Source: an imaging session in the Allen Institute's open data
# Nine somatostatin cells in visual cortex, and the one that fires between the pictures

When a familiar picture flashes again and again, most somatostatin cells in this patch of mouse visual cortex answer each flash. One does the reverse. It grows active in the grey gaps, is cut off by the next picture, and stays active if that picture fails to arrive. It looks like a cell that is waiting for something.

A coincidence in the picture set allows a partial test of that impression. One of the eight pictures drives almost no response in any of the recorded cells. When this picture arrives exactly on time, the waiting cell behaves much as if nothing had been shown. Its activity needs no break in the rhythm, and is most simply read as an after-effect of one picture that the next has failed to erase. Its neighbours also carry the last few seconds with them, some tiring with repetition and others briefly warming up.

## The circuit and the experiment

Somatostatin (Sst) cells are inhibitory neurons that mainly target the dendrites of pyramidal cells, the excitatory cells of the cortex. They draw much of their excitation from those same cells and so provide feedback inhibition. They also inhibit, and are inhibited by, a second class of interneuron, the VIP cells. In visual cortex the two classes have complementary tastes, Sst cells favouring strong stimuli and VIP cells weak ones (Millman and colleagues, 2020).

Nine Sst-labelled cells were imaged in the primary visual cortex of a seven-month-old male mouse, three at a depth of 169 µm and six at 279 µm. The mouse had met the eight pictures in 73 earlier sessions and had been trained to report changes between them. This was its first passive session of this kind, with no rewards. For an hour a picture appeared for a quarter of a second every three quarters of a second. It repeated in runs of typically 12 flashes before another took over. There were 350 such changes, and 196 flashes were left out. Five minutes of grey came before and after, followed by ten showings of a 30-second film.

A calcium indicator made the cells brighten when active. Responses are given as a percentage of resting brightness, after removing background glow and stray light from the screen. The focus drifted during the hour, so that some cells dimmed and others brightened severalfold. Slow changes in response size therefore say nothing here about learning. The pictures are called A to H, and the cells are named after their behaviour.

## One picture goes unanswered

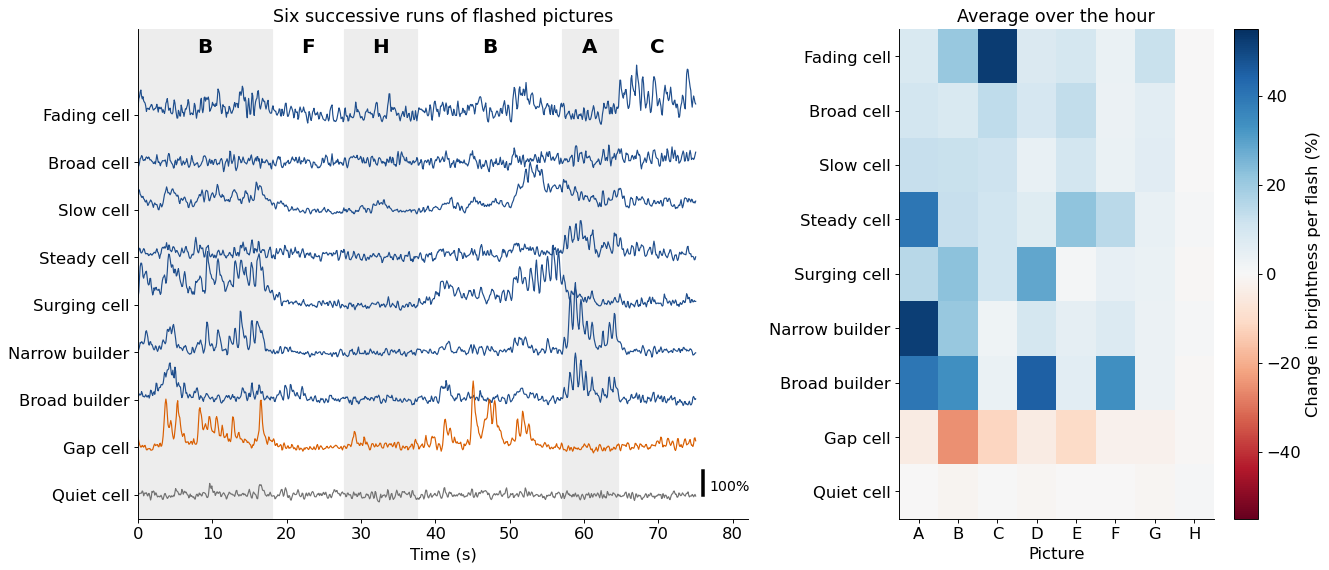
Seven of the nine cells were driven by the flashes. They reached half their response 90 to 160 ms after a picture appeared and peaked at 210 to 290 ms. A repeated flash of a cell's best picture brightened it by 13 to 52%. Without a stimulus these cells did little: six of the nine produced no clear calcium transient in ten minutes of grey.

Each had its own preferences. Three cells favoured picture A, two C and two D, and a cell gave at least half its best response to between one and five pictures. The preferences survived the drift in focus, correlating at 0.75 to 0.98 between the two half hours. A flash could be identified from the nine cells 59% of the time in held-out stretches of the session, against 12.5% by chance. Calcium left by earlier repeats helped, but even the first flash of a run was identified 43% of the time. The activity of these cells thus carries a good deal of information about what is on the screen.

They agreed on one thing. The average response to repeated flashes of picture H was within about one percentage point of zero in every cell, at both depths. Its first flash after a change drew a small response from two or three cells, and then even that vanished. The pupil widened by about 5% within seconds of a switch to H, and did so reliably for no other picture. This hints that H was a weak stimulus for the eye itself.

One explanation is that neighbouring Sst cells pool overlapping sets of pyramidal cells, all looking at the same part of the screen. If H has little contrast there, or little contrast anywhere, they will all fall silent together. This is a guess, because the pictures themselves were not available for inspection.

## A cell that fills the gaps

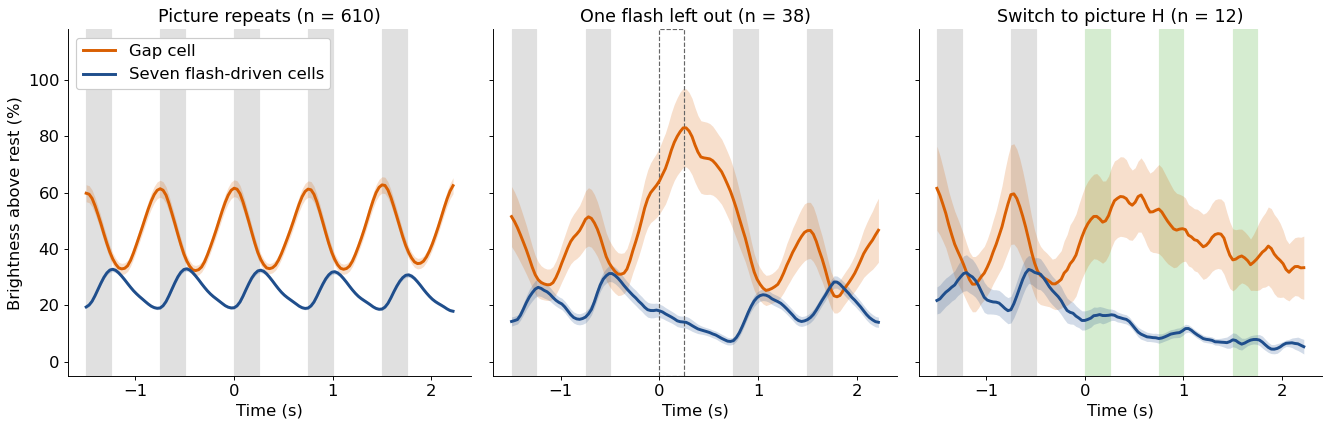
The gap cell lay in the deeper plane and was in good focus for the last 34 minutes of flashes, from which these numbers come. During runs of picture B its brightness fell to 48% above rest a third of a second after each onset. It then climbed through the grey to 99%, peaking as the next flash began. The figure pools the three pictures that produced this rhythm, with flashes shaded. Brain movement and glow from the surrounding tissue were far too small to account for it.

Grey alone did not excite the cell. It was silent on the long grey screen, and its activity in a gap depended on which picture had just gone. It was clearly active in 73% of gaps after B, 56% after C and 43% after E, but in only 1 to 9% after the other five pictures.

Following those three pictures, a normal flash pushed the cell down from 58% to 32%. When the flash was left out it stayed up, averaging 62% before and 77% after over 38 omissions. It climbed further in only about half of them, and the average crested a quarter of a second after the flash was due. Omissions during four other pictures did nothing (6% before, 7% after, 49 omissions), although they broke the rhythm just as much. The seven flash-driven cells showed no rise at omissions.

Picture H helps to separate a missing event from missing drive. On the 12 occasions when B, C or E gave way to H, a flash came on schedule, yet the gap cell was not pushed down. It averaged 42% before and 57% after, though the rise itself was unreliable. On 64 switches to other pictures it fell from 62% to 34% (p = 0.0006 for the difference). While H went on flashing, its activity ebbed over about four seconds. H may have prolonged that tail: switching to H from the remaining pictures brought weak late activity, about 16%, which omissions after those pictures did not.

The simplest reading is that certain pictures leave behind a slow excitation or rebound, while effective flashes deliver a fast inhibition that masks it. The source of that inhibition is unknown. In other work, ramping between familiar pictures and through omissions is a hallmark of VIP cells (Garrett and colleagues, 2020). Here it appears in an Sst-labelled cell, tied to particular pictures. Huang and colleagues (2026) have argued that such ramps reflect relaxation from the last stimulus and need no prediction. This one cell fits their view without proving it. If this patch of cortex barely sees H, a cell that was expecting input would also treat H as an omission.

## Repetition tires some cells and briefly warms up others

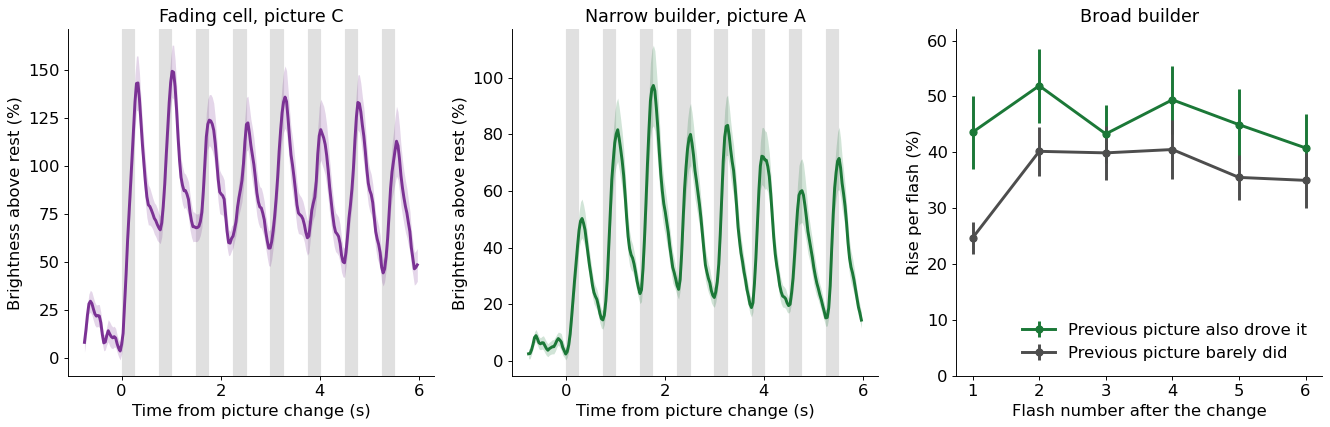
Four of the seven flash-driven cells responded most to the first flash of a new picture. In the fading cell, the rise evoked by the third to fifth flashes was 43% of the first, and by the eighth to twelfth it was 32%. In the slow, broad and steady cells the late flashes evoked 40 to 62% of the first rise. Part of this decline arises because each flash starts from the raised level left by the last: the fading cell's peak brightness fell by only about 30%, and that of the slow and steady cells hardly at all. Allowing for the decay of earlier calcium, late responses in the four cells were about 45 to 75% of the first. A short rest helped the fading cell, whose rise after a single omitted flash was 2.4 times the one before (19 omissions).

Two deeper cells, the builders, at first went the other way. Their rises to the third to fifth flashes were 1.3 and 1.5 times the first, or 1.4 and 1.9 times after allowing for decay. The growth did not last, and by the eighth to twelfth flashes their rises were back to 1.0 and 1.2 times the first. The evidence is better for the broad builder, which showed the growth in both half hours. The narrow builder showed it clearly only in the second, when it was in better focus. The remaining flash-driven cell, the surging cell, had no clear trend.

A change of picture therefore has no single meaning for this population. Across all pictures, four cells gave a rise 1.7 to 2.4 times that to the preceding repeat, while the other three gave 0.8 to 1.1 times. A mixture of depressing and sensitizing Sst cells is known from sustained stimulation (Heintz and colleagues, 2022). Here it appears with brief, thoroughly familiar pictures. Fading could be inherited from adapting pyramidal cells, while building calls for something that accumulates.

What accumulates does not seem to be recognition of the picture. The broad builder responded well to four pictures, so one effective picture often followed another. In that case its very first response was already full-sized, a rise of 44% over 76 changes. After a picture that had barely driven it, the first response was only 25% (99 changes, p = 0.005). Most of the difference was gone within two more flashes, and it survived allowance for picture identity, pupil size and drift. The slow and steady cells showed signs of a weaker carry-over, so it may not be special to cells that build.

Recent activity thus seems to prime the broad builder even when a different picture caused it. Excitatory synapses onto Sst cells are known to strengthen with repeated use (Stachniak and colleagues, 2023), and inputs shared between pictures could carry that strengthening across a change. Lingering depolarisation would also do it. So might the indicator, which can brighten more per spike when calcium is already raised, and only electrical recording could exclude that.

## Responses grow with arousal, and sometimes surge without it

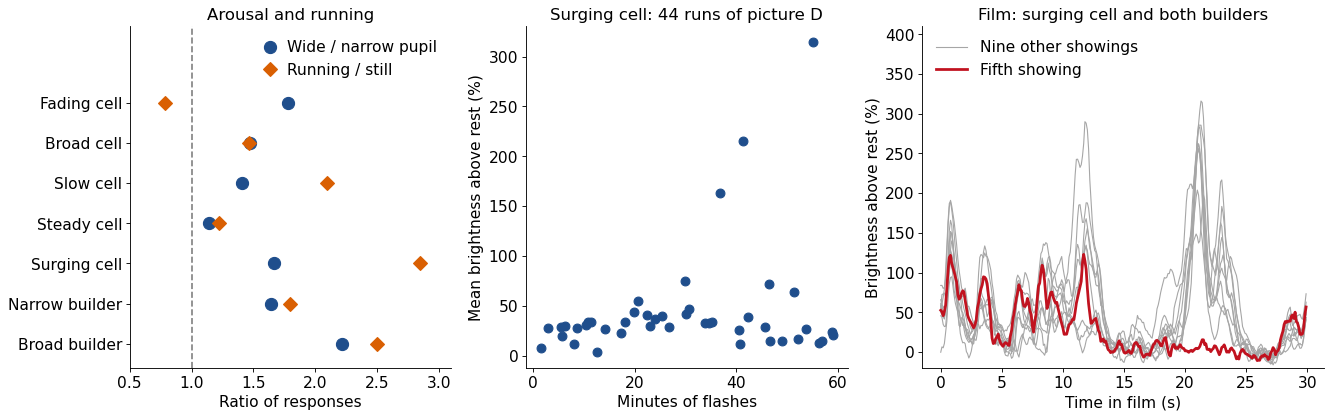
The mouse sat still for about 97% of the session, yet its state mattered. With the pupil in the widest fifth of its range and the animal stationary, responses to effective pictures were 1.1 to 2.2 times those with the pupil in the narrowest fifth. The increase exceeded chance in six of the seven flash-driven cells. Some of it could be optical, since a wider pupil admits more light and also went with a shift in measured gaze.

During eight short bouts of running, at about 5.5 cm/s, responses were 1.5 to 2.8 times larger in five cells. The steady and fading cells changed little on the few flashes available. In the two bouts that overlapped picture H, six of the seven stayed at rest, and only the slow cell brightened, by 35%. Running mostly amplified a visual response that was already there. This goes against the simple scheme in which running recruits VIP cells and silences Sst cells. It agrees with Dipoppa and colleagues (2018), who found that running strengthens Sst responses to large stimuli.

Much of the variation had no visible cause. The seven cells fluctuated together in brightness from flash to flash, with an average pairwise correlation of 0.28 once the picture and its place in the run were accounted for. Allowing for pupil, gaze and brain movement left this at 0.27. The gap cell largely stood apart from these fluctuations.

Occasionally they were enormous. In a typical run of picture D the surging cell averaged 30% above rest. In three of its 44 runs it averaged 163, 215 and 315%, and these three supplied over a third of its total response to that picture. Each surge pulsed with the flashes, lasted 10 to 19 seconds and ended when the picture changed. During the two largest the mouse was still and its average pupil size ordinary. The narrow builder, 110 µm deeper and normally with a different favourite picture, joined both at roughly 4 and 8 times its usual level. The smallest of the three began while the mouse was running. Running also accompanied a fourth surge, to about 280%, during picture A, which usually held the cell near 20%.

The opposite happened once during the film. One scene drove the surging cell and both builders on nine of ten showings, to averages of 112 to 258%. On the fifth showing all three stayed below 15%, and the steady cell gave only a quarter of its usual response. They had responded earlier in that showing and did so again a few seconds later. The pupil was small, although a similarly small pupil on another showing left the response intact. The eye was also displaced sideways, as on no other showing of that scene.

Shared surges and failures point to a common input. One guess is that these cells respond steeply to a local group of pyramidal cells, so that a modest change in that group's drive becomes a large change in inhibition. A small shift of gaze could supply such a change. It is the leading suspect for the failure in the film, and the eye measurements were too noisy to rule it out for the surges.

## The film shifts the balance between cells

The surging cell and the two builders followed the film closely, with correlations of 0.60 to 0.65 between single showings. Measured against the intervening grey, their mean activity was 2.0 to 3.6 times that in the last five minutes of flashes. These are the three cells that did not tire with repetition, and continuous input may suit them for the same reason. The split was not clean, since the steady cell also followed the film, at 1.3 times its level during flashes. The fading and broad cells, by then poorly focused, fell to about 0.4 times.

The slow cell lost the most. It had the earliest response to flashes and broad preferences, and it held a raised level between them. When its drive ended, its signal decayed with a time constant of 2.3 seconds, against 0.3 to 1.1 seconds in the other flash-driven cells. It averaged about 40% above grey in the last minutes of flashes, but during the film it averaged no more than on grey. The gap cell lost over four fifths of its activity too, apart from one brief moment near the film's end. The film was brighter, judging by the stray light, and the pupil a fifth narrower, and either may have contributed to these shifts.

The slow cell may be a different kind of neuron. This mouse line also labels some fast-spiking interneurons, though only about 3% of labelled cells in the upper layers of this area (Hu and colleagues, 2013). An early, broad, smooth response would fit such a cell, but calcium signals cannot establish its identity.

Finally, the quiet cell responded to none of the pictures and may have been suppressed by the flashing. It produced 11 brief transients in that hour, or 0.2 per minute, against 1.2 per minute both on grey and during the film. About half of those in the film came at one early scene, so the cell can be driven by vision. Those on grey came in clusters, with half falling within one half-minute, so the suppression is only suggestive.

## What this adds up to

Nine cells in one mouse cannot give the proportions of cell types, and neither pyramidal nor VIP cells were recorded. They do show how much variety one genetic label covers within a small patch of cortex. Sst activity here varied with the picture, with what came before it and with the animal's arousal. If these calcium signals translate into inhibition, nearby dendrites are restrained most by one set of cells just after a picture changes, by another after a few repeats, and by at least one cell after it has gone. While picture H repeats, they receive almost nothing extra from any of the nine.

